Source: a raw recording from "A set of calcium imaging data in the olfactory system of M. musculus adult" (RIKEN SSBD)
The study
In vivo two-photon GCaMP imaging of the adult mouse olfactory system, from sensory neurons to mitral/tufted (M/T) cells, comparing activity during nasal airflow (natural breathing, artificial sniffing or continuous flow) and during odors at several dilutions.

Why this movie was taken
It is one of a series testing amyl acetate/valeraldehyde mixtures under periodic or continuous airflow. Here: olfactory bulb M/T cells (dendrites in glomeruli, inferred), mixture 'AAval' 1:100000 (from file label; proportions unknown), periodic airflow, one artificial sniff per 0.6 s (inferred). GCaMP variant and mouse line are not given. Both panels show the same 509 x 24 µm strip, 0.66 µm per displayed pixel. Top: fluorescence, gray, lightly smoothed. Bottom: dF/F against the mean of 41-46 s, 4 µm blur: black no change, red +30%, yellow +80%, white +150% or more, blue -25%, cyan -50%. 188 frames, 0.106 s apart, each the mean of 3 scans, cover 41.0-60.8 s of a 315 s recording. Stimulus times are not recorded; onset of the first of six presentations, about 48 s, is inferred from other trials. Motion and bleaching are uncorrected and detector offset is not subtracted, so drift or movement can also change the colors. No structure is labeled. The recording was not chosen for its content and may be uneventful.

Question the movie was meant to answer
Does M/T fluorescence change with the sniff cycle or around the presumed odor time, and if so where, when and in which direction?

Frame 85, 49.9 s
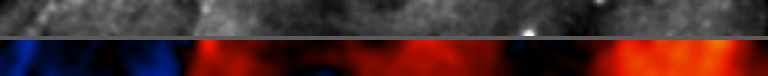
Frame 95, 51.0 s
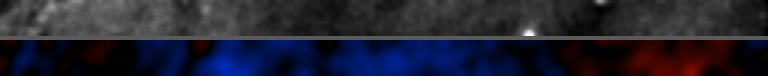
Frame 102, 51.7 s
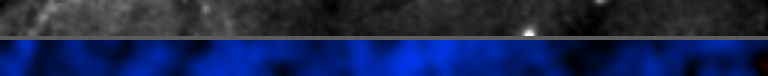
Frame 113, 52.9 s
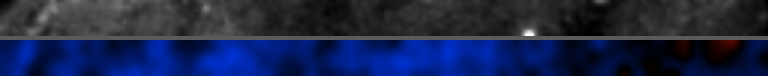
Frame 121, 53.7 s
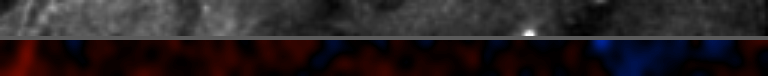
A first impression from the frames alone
A brief odor response is followed by weak sniff responses for about four cycles in two glomeruli but not their neighbors. Seen: after the bursts, sniff peaks in these two domains average about +2-5% from 50.7 to 52.6 s, against +10-12% before odor. At 51.4 and 51.9-52.0 s the near end and the far domain reach roughly +6-11%. The troughs are only slightly deeper. Peaks later recover to near pre-odor size (about +9% at 57.4 s). Inference: odor and airflow drive share a step that is temporarily depressed, such as receptor transduction, axon release or intraglomerular inhibition. The far domain also responded strongly yet keeps its sniff peaks, so response size alone does not explain the loss. Bleaching should not recover. This would let a past odor change the airflow signal of one output channel for about 2 s.

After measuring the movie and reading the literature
Sniff signals dip briefly after an odor
In two recordings from one spot in a mouse's brain, two of three smell-processing units that had just answered an odor followed the next few odor-free sniffs more weakly for about two seconds, partly because their resting signal had dropped.

What could not be tested comes first: the other five odor presentations, an airflow trace, sensory-terminal imaging and GABA block were unavailable. Cause and site are therefore open, and all counts come from one field.

With each artificial sniff of clean air, mitral/tufted dendrites brighten and dim every 0.6 s. At about 48.6 s three domains respond strongly to odor for roughly two sniffs. In the four clean sniffs at 50.6-52.9 s, sniff amplitude is reduced in 4 of 4 domain-trials (two domains, two periodic movies). In the second domain it is 0.72 and 0.64 of pre-odor; in the first, 0.83 and 0.68. Each lies below all 19 of its contiguous control windows, although the first domain in the main movie only just does (0.83 against 0.84) and has a similar dip at 54 s. The result holds across 36 analysis choices and deepens after subtracting neighboring signal. A simulated constant rhythm with the same sampling and averaging gives 0.97-1.03, so the preparation of the movie did not produce it.

The first reader's peak measure overstated it. About 70% of the peak loss in the second domain is a lower baseline. Continuous-airflow movies show the baseline drop too (2 of 2). Through control cycles, baseline and amplitude fall together, though a further 8-17% loss remains in 4 of 4 domain-trials. The simplest account is depression of the whole glomerular output after strong excitation, perhaps exaggerated by indicator nonlinearity.

The selectivity claim is weak. The far domain keeps its average amplitude in 2 of 2 trials, but its mean is still raised, its amplitude lies below its own baseline relation in both, and its baseline drops later. In the second movie its first cycle is also weak. Residual odor carried by each sniff could hide the same depression. The near end is too noisy to be a control, and the shoulder is itself slightly reduced (0.92, 0.87).

The source text was unavailable and the record is silent; Iwata et al. 2017 is the inferred paper. The nearest opened paper, PMC4585128, reports glomerular habituation after 30 s of odor, lasting minutes. What remains new is a shorter version, seen with clean-air sniffs in M/T dendrites after a brief odor. It is a real, modest, predictable effect in this field, with mechanism and glomerular selectivity unproven.

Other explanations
1) GCaMP nonlinearity (smaller transients at lower baseline calcium). For: amplitude tracks baseline, log-log exponent 1.1-1.4 in G1/G2. Against: cannot cause the baseline drop, and an extra 8-17% loss remains. About 25% as a major part of the amplitude loss.
2) Weaker nasal airflow after odor. For: no airflow trace; shoulder slightly weak (0.92, 0.87); N too noisy to exclude it in the main movie. Against: G3 about 1.0; loss grows after shoulder subtraction; baseline also drops in continuous flow. About 7%.
3) Bleaching. For: persistent baseline loss to 61 s in continuous movies and incomplete recovery in file 40. Against: partial recovery of amplitude within 2-4 s. May explain the residue; about 5% for the transient.
4) Blood absorption or movement. Absorption scales mean and amplitude equally, but G2 amplitude is 0.72/0.64 against mean 0.83/0.77, and the raw mean drop is smaller still. Registration: pre-to-post change <=0.05 px in both periodic movies; 0.17 px in x pre-to-late in file 40 and in file 37 pre-to-post, still small against 60-100 px domains. About 4%.
5) Sampling or averaging: excluded at this size by simulation.
6) Chance: about 5% for G2, about 25% for G1 in the main movie alone.
7) Residual odor props up G3: mean still raised, falling below baseline later; about 55-60%, compatible with the main explanation.

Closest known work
Nearest opened paper: PMC4585128 (passages opened). A 30 s odor lowers later glomerular odor responses to about 70% for minutes, attributed to peripheral sensory neurons. Same: odor history depresses responses of activated glomeruli. Left as new here: a brief odor, probed by clean-air sniffs, in M/T dendrites, over about 2 s, in one field.
PMC8059884 (passages opened): M/T suppression often accompanies reduced glutamate; candidates adaptation, receptor inhibition, loss of external tufted drive; some responses decay slowly after offset, as in G3. No post-odor clean-air amplitude in passages seen.
PMC7378796 (passages opened): sniff-locking in sensory terminals and M/T cells. PMC6397952 (passages opened): M/T coding of sniff-to-sniff concentration change, proposed to rest on history-dependent adaptation. PMC3610170 (passages opened): sniff-by-sniff habituation during odor. PMC5719977 (passages opened): odor on background, little on offset in passages seen. PMC12506969 (passages opened): airflow detection. PMC5179112 (passages opened): respiration gating. PMC8474650: abstract only.
Iwata 2017: not opened, known only through citations. PMC6596515 and PMC3761593 could not be opened.

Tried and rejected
Sampling alias: a constant asymmetric waveform sampled at 0.106 s with three-scan averaging gives post/pre 0.97-1.03 (6 of 6 phases), single cycles 0.90-1.09, so the G1/G2 loss is not made by averaging. Display smoothing blurs space, not the compared times; gamma was inverted and ROI clipping is negligible outside the response. The excerpt (one of six presentations) cannot create the dip but prevents testing whether it is typical. Movement, duplicate frames and chance for G2 rejected. Pure proportional attenuation rejected. No consistent post-odor phase shift across four cycles. N rejected as a clean control. Continuous movies used only for baseline. The random-draw p values ignore autocorrelation; contiguous windows are preferred.

